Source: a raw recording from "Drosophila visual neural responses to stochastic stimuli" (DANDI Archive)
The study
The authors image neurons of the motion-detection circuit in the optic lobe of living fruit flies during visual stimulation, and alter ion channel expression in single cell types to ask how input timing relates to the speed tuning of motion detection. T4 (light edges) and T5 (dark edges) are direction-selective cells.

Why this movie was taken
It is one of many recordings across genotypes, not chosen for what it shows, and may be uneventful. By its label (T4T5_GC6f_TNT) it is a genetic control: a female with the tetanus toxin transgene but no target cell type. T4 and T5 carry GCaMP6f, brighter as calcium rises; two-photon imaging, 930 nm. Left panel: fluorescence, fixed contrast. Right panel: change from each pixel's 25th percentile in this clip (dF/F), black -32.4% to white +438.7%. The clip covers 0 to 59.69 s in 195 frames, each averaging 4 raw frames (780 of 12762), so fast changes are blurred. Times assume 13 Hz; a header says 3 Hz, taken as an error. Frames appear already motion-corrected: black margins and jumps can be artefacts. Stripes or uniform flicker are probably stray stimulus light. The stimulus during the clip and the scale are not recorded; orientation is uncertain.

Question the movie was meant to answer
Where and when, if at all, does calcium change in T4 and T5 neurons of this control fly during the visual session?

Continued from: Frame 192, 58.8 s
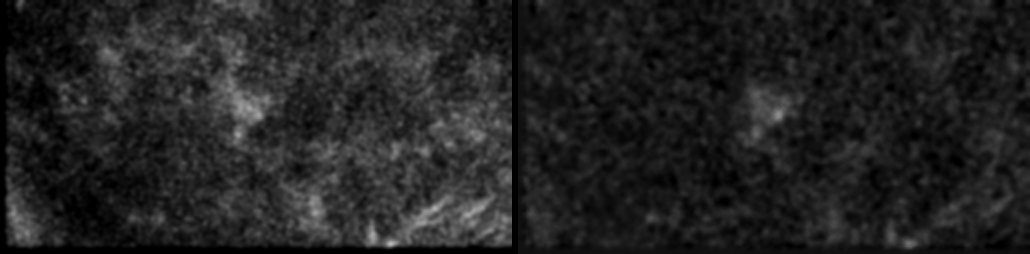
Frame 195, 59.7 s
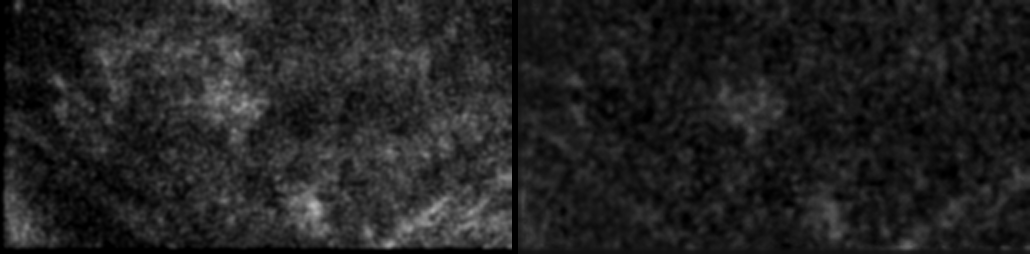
T4 and T5 neurons in the inward group fall by about half and then hold, and no clear group takes over ahead of them. Their brighter boutons are lost within about 0.3 s, leaving a haze near 65% dF/F from 59.1 s that is forked at 59.4 s and broader at 59.7 s but stays at the same site. Steady weak input fits a level remnant better than GCaMP6f decay alone. Without any stepping to new cells, this response is not a travelling sweep like the earlier four, at least before the clip stops.

A short process near the tissue margin, beside the corner fibres, rises to about 100% at 59.1 s and stays near that level while it blurs. It may be an active neurite, or one brought in by a small change of depth as the fibres sharpen; the frames do not decide.

The clip ends while the light background is still raised, probably early in another light-edge period. Overall, this control's T4 and T5 cells responded in brief, ordered sequences whose timing is shared with other control flies, separated by quiet and by a few longer local responses.

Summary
T4 and T5 neurons compare light and dark edge signals from neighbouring points in visual space, and their calcium reports locally detected motion. Here GCaMP6f showed a mostly quiet neuropil crossed by four travelling responses of about three seconds each. From 11.1 to 15 s and again from 23.4 to 26.8 s, neighbouring groups activated in succession from beside the dim region to the far margin, along the same curved band. From 32.3 to 36 s and from 44.9 to 48 s the order was reversed, and the active band was displaced by roughly a tenth of the imaged width. Each group faded within about a second, although a few neurites stayed active for seconds after the second and fourth sweeps. Other activity was local: a cluster at 0 s, a deep site from 0.6 to about 5 s, two alternating sites at 38.8 to 44.3 s, and weak responses at 8.0 to 11.1 s and from 57.2 s. The light background rose around the first and third sweeps and fell around the second and fourth.

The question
The movie answers much of it. Calcium rises in T4 and T5 neurites in four ordered sweeps, at 11.1 to 15, 23.4 to 26.8, 32.3 to 36 and 44.9 to 48 s, with near-rest activity between them, as at 15.4 to 23.1 and 28.3 to 31.4 s. The tissue stays in place while the front moves, so the sweeps are not image motion, and the change at 25.8 s is the second sweep continuing rather than a shift in depth. Visual drive is well supported: three other genetic control flies respond in the same windows and share the background changes. Light edges driving T4 (first and third) and dark edges driving T5 (second and fourth) are likely, but remain inferred, because the stimulus is not recorded and the cells are not separately labelled. In another laboratory, T4 and T5 recordings began with light and dark edges moving in four directions (PMC13211874). The movie cannot identify layers with certainty, give fast kinetics, or show what the toxin transgene does without flies that lack it.

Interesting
1. Opposite sweeps used neighbouring, displaced bands, while sweeps in the same direction shared one. Subtypes with opposite preferences ending in adjacent lobula plate layers (PMC5582866) would explain it. Confidence is high for the displacement and moderate for the layers. Mapping direction preference for each bouton in the same plane, with a layer marker, would test it.

2. The two sweeps along one band overlapped broadly but lit different fine patterns, and only the second and fourth left neurites beside the dim region active for seconds. T4 and T5 terminals intermingled in one layer could do this, with slower decay or renewed drive in some T5 cells. Confidence is moderate for the first point and low for the second. T4-only and T5-only drivers with the same edges would separate them.

3. The corner beyond the dim region flared with the first and third sweeps (12.0 and 35.1 s), each time as the front passed the same part of the neuropil, and not with the other two. It may be a second retinotopic region responding only to light edges, such as T4 dendrites in the medulla, or another layer. Confidence is low; brief depth changes are less likely but possible. Imaging a larger field, with a calcium-independent marker, would show what it is.

